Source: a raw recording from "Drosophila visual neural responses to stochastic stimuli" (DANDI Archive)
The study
The authors alter ion channel expression in single cell types of the fly's motion-detection circuit, image neurons in the optic lobe of living flies viewing visual stimuli, and ask how the timing of the inputs affects motion detection. T4 (light edges) and T5 (dark edges) are direction-selective cells; Mi1 is an excitatory input to T4.

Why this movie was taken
It is one of many recordings across genotypes. Going by its label (T4T5_GC6f_Mi1), this female is a genetic control with the Mi1 driver and no manipulation. T4 and T5 express GCaMP6f (brighter when calcium rises), imaged by two-photon. Left: fluorescence. Right: change from baseline (dF/F against each pixel's 25th percentile in this clip; -39.7% black, +535.5% white). The clip covers the first 59.69 s, 195 frames about 0.31 s apart, each averaging 4 raw frames, so faster changes are blurred. Times assume 13 Hz; the series header says 3 Hz, taken to be an error. Stored frames appear already motion-corrected, which can leave black margins and jumps. Stripes or uniform flicker are probably stray stimulus light. Bleaching is uncorrected. What was shown and when, and the scale, are not recorded.

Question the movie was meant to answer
How does calcium in T4 and T5 neurons behave over time during a visual stimulus session in a control fly?

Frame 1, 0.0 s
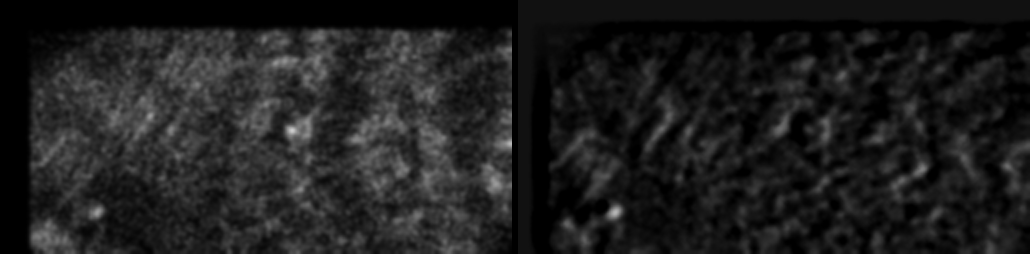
T4 and T5 are the fly's first direction-selective neurons along the ON and OFF motion pathways. T4 dendrites in the medulla receive excitation from Mi1 and Tm3 along with inputs that have different timing or sign, while T5 dendrites in the lobula collect OFF signals from Tm cells. From other work, each cell compares neighbouring points in visual space, responds best to one of four directions, and sends its axon to the matching lobula plate layer. GCaMP6f reports the calcium that follows this integration. Because Mi1 is unmanipulated here, the recording should show how the circuit behaves with normal input timing, against which altered flies can be compared.

At this moment T4 and T5 show no strong, coordinated response. Their processes form a dim, mottled neuropil, with slanting streaks on one side that are probably bundled neurites and a few brighter spots that could be terminals, varicosities or cells with more indicator. Calcium is close to baseline across most of the tissue. The strongest dF/F spot sits beside a dark one, so slight tissue displacement could explain it as well as calcium entry. One frame cannot separate T4 from T5, identify the layer, or tell whether a stimulus is on.

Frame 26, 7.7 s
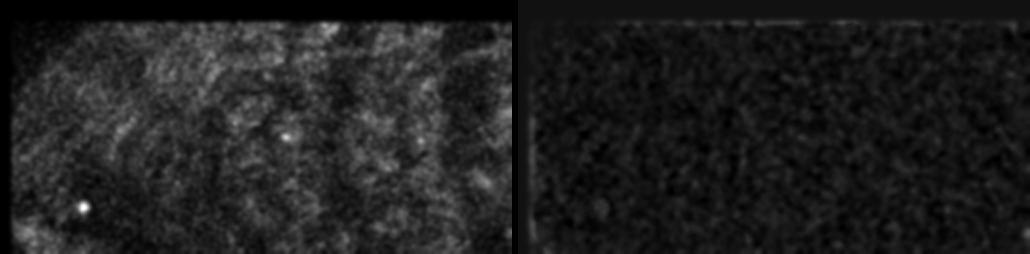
T4 and T5 stay near resting calcium through this interval, and no column, layer or bundle of neurites brightens together. What changes is the position of the tissue. The neuropil shifts over the first few seconds and then nearly settles, while the streaked, paired bright and dark dF/F pattern fades, mostly by 3.7 s. This supports displacement rather than calcium entry as the source of the strongest early dF/F spot. That compact bright structure becomes rounder and sharper by 7.7 s, yet its dF/F falls close to zero, so it is probably an indicator-rich process or varicosity moving into focus, not a neurite becoming active.

The central varicosity-like patch changes shape and ends with a small bright point, but this is no larger than its earlier fluctuations. Quiet T4/T5 fit the absence of an effective motion stimulus, although a stimulus outside these cells' receptive fields or preferred directions would look the same.

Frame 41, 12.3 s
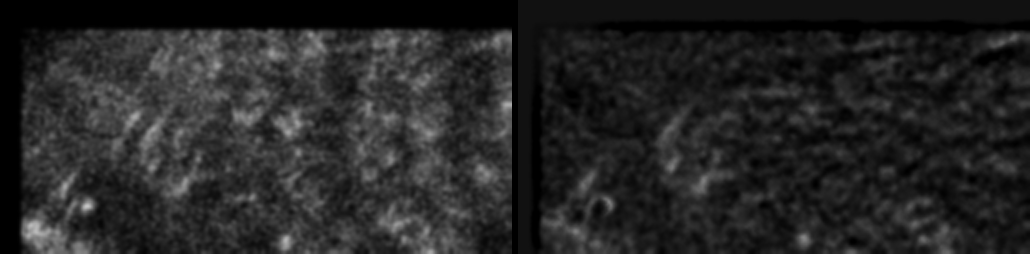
T4 and T5 processes near the lower side of the neuropil begin to take up calcium, while the rest stays near baseline. In a group of parallel, slanting neurites, streaks begin faintly at about 10 s, are clearer by 11.7 s and strongest at 12.3 s, in both fluorescence and dF/F. At 12.0 and 12.3 s several terminal- or varicosity-like spots also light up along the lower edge of the neuropil, well away from these neurites.

The tissue does shift by several pixels from 12.0 s, so the compact bright process shows a dF/F crescent that switches sides, and the streaky dF/F across the neuropil is mostly motion. Yet after allowing for that shift, the resting texture of the neuropil matches earlier frames as well as before, so a large change of imaging plane is unlikely. Calcium entering a few neighbouring processes, summed by GCaMP6f over hundreds of milliseconds, is the better reading for the new spots.

Most of the neuropil shows no matching rise yet. Whether the activity spreads to neighbours in order or stays put would help separate a moving stimulus from spontaneous activity.

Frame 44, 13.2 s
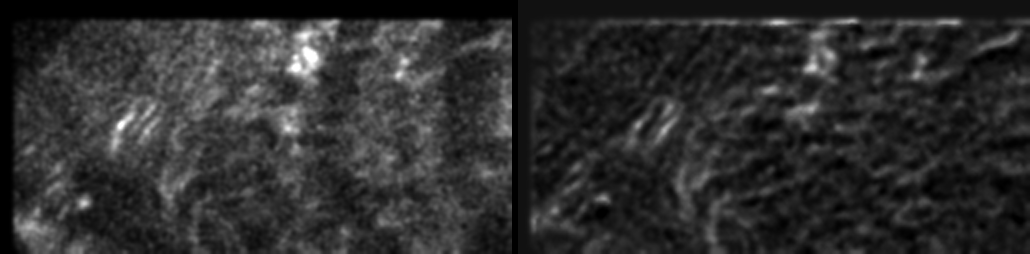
T4/T5 processes now respond one after another, in an order that runs across the neuropil. At 12.6 s a forked neurite beside the slanting bundle flares strongly in fluorescence and dF/F, with weaker curved branches around it. It dims by 12.9 s and has largely faded at 13.2 s, when the slanting neurites farther up sharpen and a cluster of terminal- or varicosity-like spots lights up toward the upper edge, in one of the bright bands of neuropil. Following the lower-edge spots of 12.0-12.3 s, this makes a front that moves from the lower toward the upper side.

A rise within one averaged frame and decay over a few hundred milliseconds fit brief calcium transients reported by GCaMP6f. The optic lobe neuropils are retinotopic (PMC5582866), so a stimulus moving across the visual field would drive neighbouring receptive fields in just such a sequence. Spontaneous activity would not be expected to keep this order.

The tissue is still shifting and the streaky dF/F at 13.2 s reflects that, but the compact bright process and the neuropil texture stay recognisable while these sites flare, so calcium is the likelier cause. At any one moment only a strip of tissue is active.

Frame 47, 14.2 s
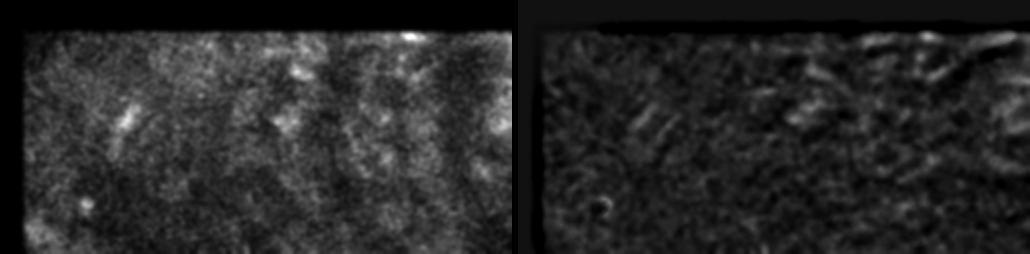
The front of T4/T5 activity reaches the upper edge of the neuropil, where groups of terminals or varicosities pass through brief, staggered calcium transients. The cluster that lit up at 13.2 s grows brighter at 13.5 s, then loses most of its signal by 13.8 s. A neighbouring pair of spots, faint at 13.2 s, peaks at 13.5 s, stays bright at 13.8 s and has nearly faded by 14.2 s. A third spot beyond the pair, still closer to the edge, appears at 13.5 s and outlasts both, although the image edge now cuts across it.

This fast rise and slightly slower fall fits GCaMP6f following short bursts of calcium. Because sites from the lower edge to the upper edge have peaked in order over about two seconds, a stimulus crossing adjacent retinotopic receptive fields is now the best explanation. In other control flies of this dataset, fronts also cross the neuropil at about 9-14 s, which fits a shared stimulus schedule, although the stimulus itself is not recorded.

The slanting neurites swell in dF/F at 13.5 s and then fade, so calcium contributes there too. The tissue is displaced by a few pixels, which adds streaks and crescents but does not account for the order.

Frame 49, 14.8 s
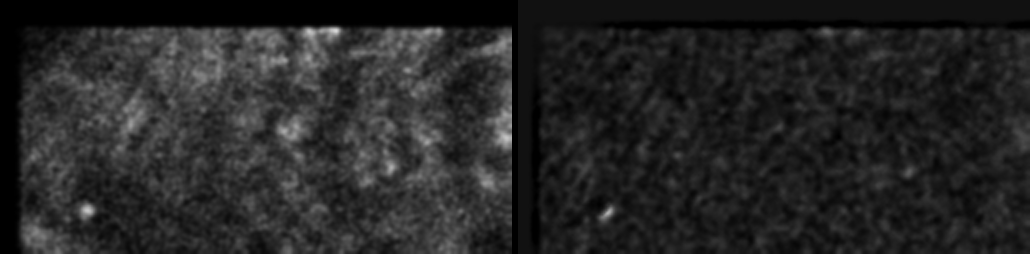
T4 and T5 return to near-resting calcium once the front has left the imaged tissue. The spot that had outlasted its neighbours at the upper edge is gone by 14.5 s even though slightly more tissue there is in view, so it dimmed or left focus rather than being cropped. The slanting neurites lose their strong fluorescence over the same frame and remain only as a faint, broad streak. The central varicosity-like patch stays bright while its dF/F falls to baseline, which suggests much of its brightness is resting indicator.

GCaMP6f decay after a stimulus has passed explains these fades, since the last sites to be reached are also among the last to go dark. The tissue settles toward its usual place at the same time, so movement may sharpen the drop. The compact bright process still shows a dF/F edge beside a dark one.

A weak, even glow that rose from about 11 s remains. It adds a similar amount inside the neuropil, in the dark gaps and outside the tissue, so it is probably stray light from a brighter stimulus screen rather than calcium. If so, a light edge may have crossed the screen during the sweep, which would suit T4, but this is a guess.

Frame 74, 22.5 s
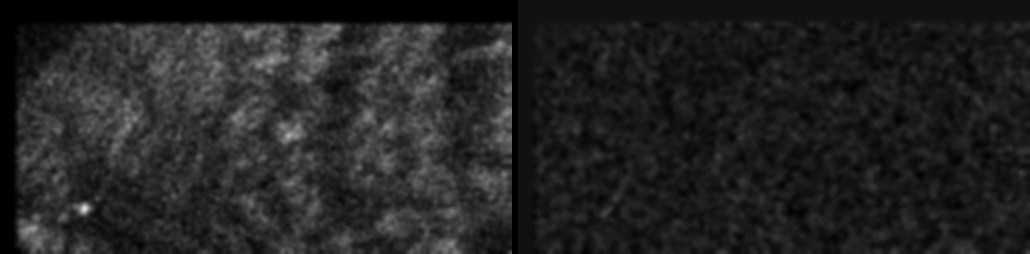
T4 and T5 stay near resting calcium through this interval, with no group of terminals, layer or neurite bundle flaring as some did between 12.0 and 13.8 s. The neuropil keeps its mottled pattern, and the central varicosity-like patch stays bright with dF/F near baseline, which supports resting indicator as the source of its brightness. Tonic calcium would be hidden, because each pixel's baseline comes from this same clip.

The slanting neurites look sharper at 17.2 s and again at 21.2 s, but without a matching dF/F rise. Small focus shifts explain these reappearances better than calcium entry. They change the neurites' brightness only slightly, whereas it about doubled at 13.5 s, so focus alone does not account for the earlier flare. The compact bright process still carries a small dF/F crescent that changes shape and almost vanishes by 22.5 s, so residual motion is small.

The probable stray screen light stays raised throughout. A steady bright screen without moving edges would leave these direction-selective cells quiet, though flashes or motion outside their tuning could look the same, and brief local transients could be missed.

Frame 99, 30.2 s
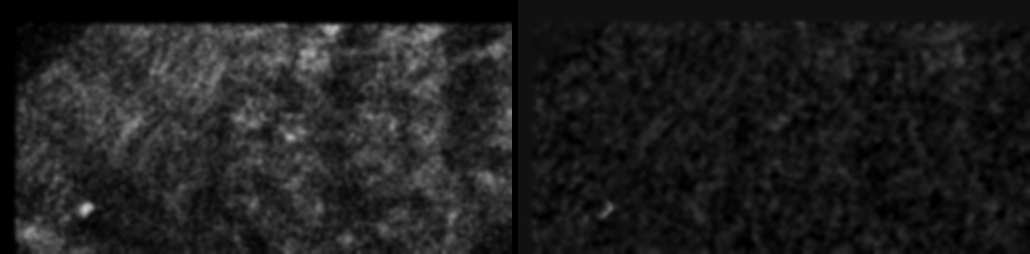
A weaker run of T4/T5 activity crosses part of the neuropil, again starting low and ending at the upper edge. It begins at 24.0 s with spots at the lower edge of one neuropil band, joined at 24.3 s by sites higher in that band. A ring-like process near the lower edge stays lit until about 25.8 s, while a thin horizontal process appears higher up at 25.2 and 25.5 s. At 25.5-25.8 s a compact terminal- or varicosity-like spot lights up at the upper edge, and a second upper-edge site across a dark gap brightens over the next second. The slanting neurites do not flare. This order matches the sweep of 12.0-13.8 s, so a stimulus crossing neighbouring retinotopic fields probably drives it, and three of four other control flies show fronts near this time.

Probable stray screen light falls back between about 24 and 27 s. A dark edge following the earlier light one would explain both changes and would favour T5, but the stimulus is not recorded.

The upper-edge sites then stay modestly raised and are weaker by 30.2 s. Seconds of elevation outlast one GCaMP6f transient, so repeated or sustained input would be needed, though slight drift in depth could also keep indicator-rich processes in focus. The broad dF/F patch outside the slanting neurites at 24.9-25.5 s accompanies a tissue shift and soon fades, so movement is likelier there.

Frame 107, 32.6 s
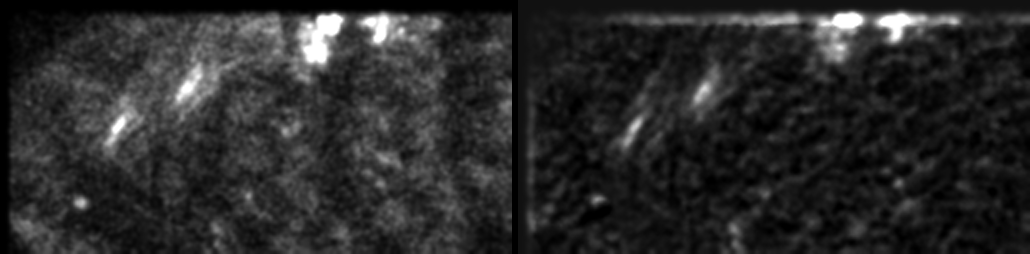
Groups of T4/T5 processes undergo a strong calcium rise, ending about 1.5 s of near-resting signal. At 32.3 s one neurite high in the slanting bundle and the compact spot at the upper edge brighten together. By 32.6 s a second neurite, lower in the bundle, has flared and the upper-edge site has grown into two intense clusters, both visible in fluorescence. They lie in the same part of the neuropil as the clusters active at 13.2-13.8 s, so probably many of the same terminals are active again.

At 32.3 s the compact bright process has barely moved and shows almost no dF/F crescent, so this onset meets the earlier test for calcium rather than displacement. At 32.6 s the image edge and the tissue begin to shift together, which points to alignment of the stored frames rather than brain movement, and this makes the streaky dF/F. The dF/F line along the edge also inflates the spots touching it, but one cluster rises well inside it.

Separated sites rising within about 0.3 s, all toward the upper side, suggest shared drive. A moving stimulus entering from the opposite side to that at 12 s is likely; activity linked to the fly's own movement remains possible. Much of the lower neuropil is still near baseline.

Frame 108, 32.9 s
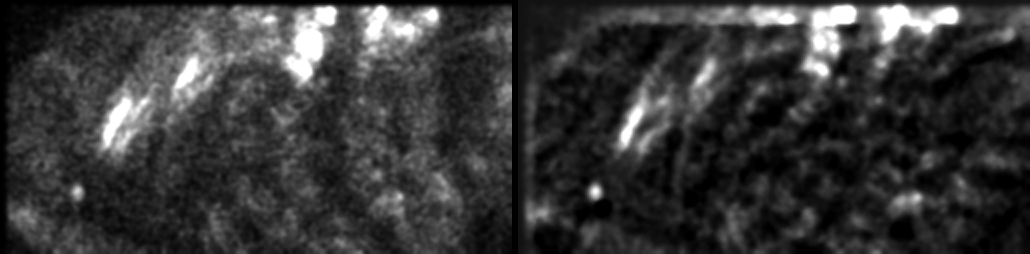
The T4/T5 calcium rise continues and recruits neighbouring processes farther from the upper edge. In the slanting bundle, the lower neurite becomes longer and brighter and a parallel branch appears beside it, while the upper neurite gains little. At the upper edge, one cluster resolves into several terminal- or varicosity-like spots reaching deeper into the neuropil, and the other spreads sideways to further spots.

The compact bright process and the image margin have jumped together toward the upper edge by about the same amount. The brain itself has therefore hardly moved; the jump comes from alignment of the stored frames, perhaps pulled by the bright activity. It leaves paired bright and dark dF/F beside the compact process and wavy dF/F elsewhere. The first cluster extends the opposite way, and with the jump allowed for the growing neurite and cluster still reach new tissue, so calcium entering more processes is the likely cause.

Signal building and advancing over about 0.6 s fits successive recruitment of neighbouring cells, as a stimulus crossing retinotopic columns would produce, with GCaMP6f summing their calcium. Activity linked to the fly's movement remains possible. The response is strong but still occupies only part of the neuropil.

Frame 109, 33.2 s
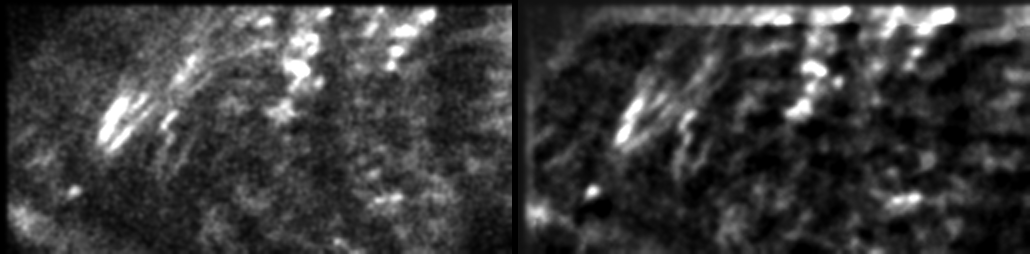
The active front in T4/T5 moves from processes nearest the upper edge to others deeper in the neuropil. In the first cluster, the spots close to the edge lose much of their dF/F, a site just below them stays bright, and new terminal- or varicosity-like spots light up beyond it. A few spots also appear on the inner side of the second cluster. In the slanting bundle, the upper neurite dims and the lower one persists with clearer parallel branches, while a thin, branched neurite appears beside it, farther along the same path.

The compact bright process barely moves between these frames, and the persisting site stays in place, so displacement does not explain the new spots. The resting texture of the neuropil is still recognisable, which argues against a large tilt. Staggered calcium transients explain the change, with GCaMP6f decaying in some cells as it rises in others.

Two clusters and a neurite bundle advancing in the same direction at once is what a motion stimulus crossing neighbouring retinotopic columns should produce. It is the reverse of the lower-to-upper order seen at 12.0-13.8 s. The wavy dF/F away from these sites remains an alignment effect.

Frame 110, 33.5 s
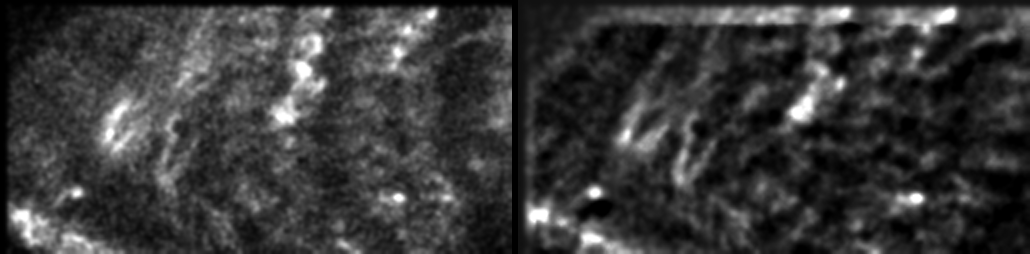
The T4/T5 response passes its peak in the processes reached first while activity persists at the deepest sites. In the slanting bundle, the upper neurite loses most of its dF/F and the lower one keeps only a bright tip, although the parallel branch beside them holds its signal. The thin, branched neurite fades along its upper part and brightens toward its lower fork. In the first cluster, sites nearer the edge dim further while the innermost site grows brighter and longer. The second cluster's inner spots also weaken.

A fall this fast fits GCaMP6f decay after calcium entry stops, with later-driven processes still rising. The compact bright process barely moves, so sideways displacement cannot explain these opposite changes.

A bright band now stands out at the lower corner, beyond that process, in both fluorescence and dF/F. Part of it was already in view as dim tissue, and this part has about doubled in brightness, as it had risen more weakly around 12.9 s; the shifted frame exposes the rest. Calcium in T4/T5 processes there is therefore likelier than tilt. The ordered spread across columns continues to favour a moving stimulus.

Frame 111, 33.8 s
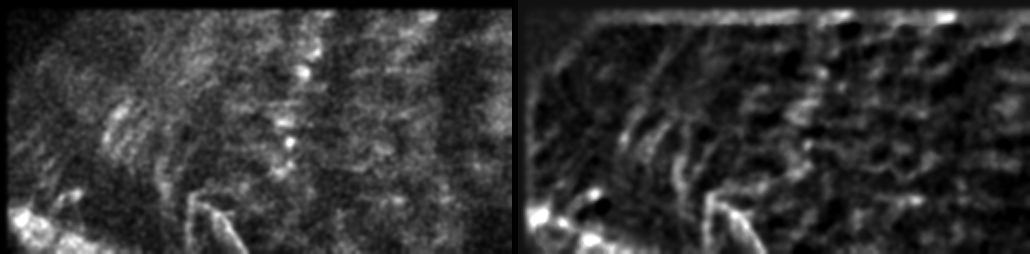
The front of T4/T5 activity reaches the lower side of the neuropil as the processes lit earlier lose signal. A sharply forked neurite, inconspicuous at 33.5 s, is bright in both fluorescence and dF/F at the lower edge. A fainter row of spots runs from its fork toward new bead-like spots below the first cluster, so these could be parts of one cell, though one plane cannot prove it. Meanwhile the cluster's innermost site, the second cluster and an isolated spot deeper in the neuropil fade, and the slanting bundle dims into short curved branches.

Calcium entering newly driven neurites while GCaMP6f decays elsewhere explains this. The fork lies at the end of the path already followed by the slanting bundle and the thin branched neurite, and the bead-like spots continue the path of the first cluster, as a stimulus still moving across columns would predict.

The stored frame remains shifted, which brings tissue normally below the edge into view and so helps show the fork. That shift, with the wavy dF/F and displaced margin, comes from alignment; the neuropil keeps its recognisable texture, so a large plane change is unlikely. The lower corner band stays bright.

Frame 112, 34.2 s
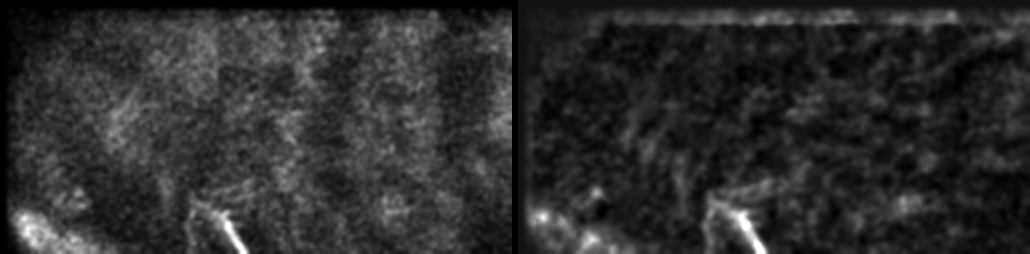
The forked neurite becomes the dominant T4/T5 signal as almost every other site lit since 32.3 s falls toward rest. Its thicker limb brightens strongly in both fluorescence and dF/F, while the thinner limb dims. The row of spots leading from the fork now resolves into fine, nearly continuous strands, supporting a branched process, but the bead-like spots beyond them fade, so the proposed link to those spots remains unproven.

Calcium building in the last neurites reached, with GCaMP6f decaying in those driven earlier, is the likely cause, and fits a front now leaving by the lower edge.

The stored frame has moved part of the way back toward its usual alignment, and the compact process is smeared, so this averaged frame probably spans several positions. That smear, rather than a deeper plane, can explain why the slanting neurites and upper spots blur into diffuse neuropil, and it makes the opposite changes in the two limbs hard to interpret. The lower corner band persists but dims, as calcium falls there. Activity is now confined to the lower margin.

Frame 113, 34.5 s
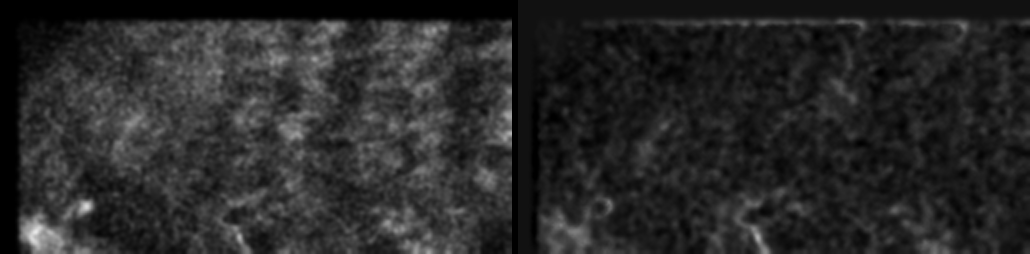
The forked neurite loses most of its signal, and T4/T5 fall close to rest, ending most of the episode that began at 32.3 s. Its thick limb shrinks to a thin, curved line in both fluorescence and dF/F. The thinner limb is no longer distinct, and the fine strands break into faint patches.

GCaMP6f decay accounts for much of this: the limb's peak brightness roughly halves in 0.3 s. The change in shape has a simpler cause than a tilt. The stored frame has returned to its usual alignment, so the lower part of the fork now lies below the image edge, and the smear that thickened the limb in the previous frame is gone. The compact process becomes sharp again and carries a dF/F ring, probably a mismatch with its own baseline.

The lower corner band keeps about twice its resting fluorescence, so calcium is still decaying there. The central varicosity-like patch re-emerges with little dF/F, again suggesting resting indicator.

The fork was therefore probably a late-driven neurite rather than one revealed by a change of plane, although the shifted frame exposed more of it.

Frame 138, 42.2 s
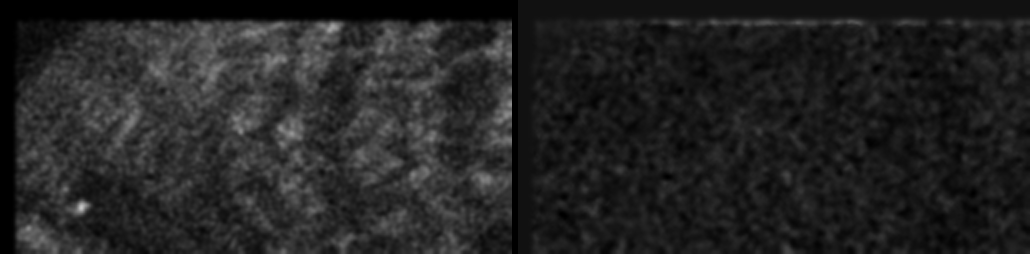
T4 and T5 settle back to resting calcium and mostly stay there. The last part of the sweep shows at 34.8 s, when a patch at the lower edge of the second neuropil band is bright in fluorescence and dF/F; it has gone by 35.1 s. By 35.7 s the forked neurite is gone and the lower corner band, after fading smoothly over about a second, has lost its dF/F. This gradual fade, with the image steady, suits GCaMP6f decay better than a sudden return of the imaging plane. The compact process stays sharp, with only a small crescent at 38.2 and 40.9 s, so little motion remains.

The slanting neurites look like a narrow loop at 35.7 s and a short bar by 42.2 s without matching dF/F, so this is resting indicator seen at slightly different focus. One small terminal- or varicosity-like spot brightens in fluorescence and weakly in dF/F at 38.2 s and is gone by 39.7 s. It could be an isolated calcium transient, spontaneous or locally driven, but no neighbours join it.

The weak glow taken for stray screen light has risen again since the sweep, as it did after the one at 12-14 s, and stays raised here. No sustained or widespread motion response follows.

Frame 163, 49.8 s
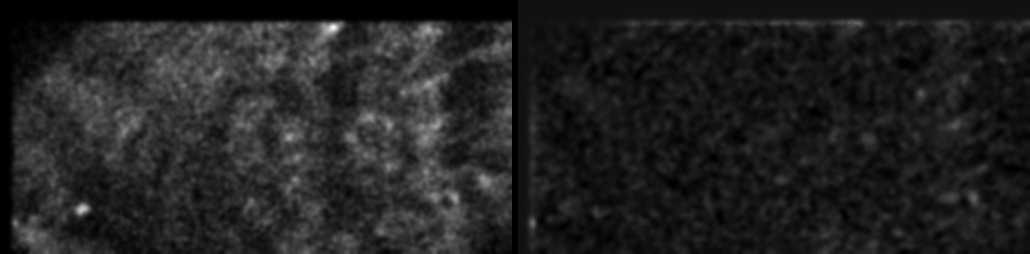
A weak run of T4/T5 activity passes along the neuropil band away from the slanting neurites, this time from the upper toward the lower side. A spot near the upper edge brightens at 44.9-45.2 s, terminal- or varicosity-like spots farther down stand out at 45.8-46.2 s, and a group at the lower edge is strongest at 46.5 s and fading at 46.8 s. The image stays still, so calcium entering neighbouring processes in turn is the likely cause. This reverses the order seen at 24.0-25.8 s, and three of four other control flies show fronts between about 46 and 49 s, so a stimulus moving across the retinotopic map probably drives it. The slanting neurites do not flare.

The probable stray screen light begins to fall at about 48 s, as it did with the weak run at 24 s. Both weak runs may therefore follow a dark edge, and T5, but the stimulus is unrecorded.

At 49.8 s a few scattered sites in the same band, including a small ring-like one, show weak dF/F. They come after the run has passed, and slow calcium or slight drift could explain them. The upper-edge spot stands out from 44.6 s with little dF/F apart from the margin line, so its brightness may vary with edge position, which leaves the sustained elevation of 26-30 s uncertain.

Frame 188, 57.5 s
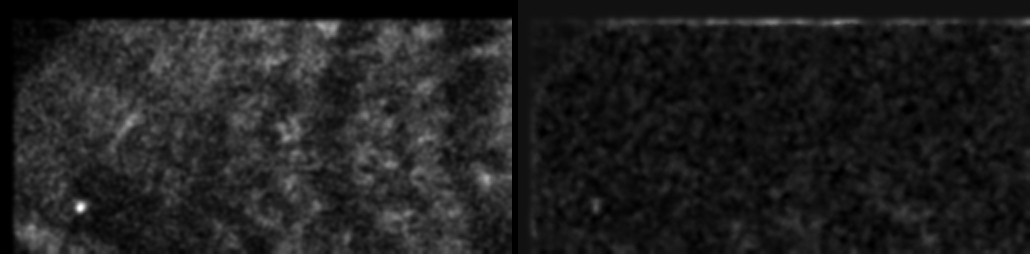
T4 and T5 stay mostly at resting calcium through this interval, and no group of terminals, layer or neurite bundle flares. A few sites in the outer part of the second neuropil band keep a weak elevation left from 49.8 s. The small ring-like structure stays about 50-60% above its own baseline until about 52 s, with weaker sites higher in the band, and all are close to rest by 54 s. A plateau of several seconds outlasts one GCaMP6f transient, so weak sustained calcium or a slow change of focus could cause it; these small signals cannot separate the two.

A short process nearby sharpens to a point at 51.1 s, blurs at 52.3 s and reappears as a bar at 55.1 and 56.3 s, without a clear dF/F rise. The slanting neurites likewise thin to a fine line by 57.5 s with dF/F near baseline. Both are probably resting indicator seen as focus varies slightly, and the compact process's small, intermittent dF/F crescent shows that some motion remains.

The probable stray screen light is low again, and no front crosses the tissue. This long quiet suggests that no effective motion stimulus is driving the imaged cells, although one outside their receptive fields or tuning would look the same. Sustained calcium would also be hidden in the clip's own baseline.

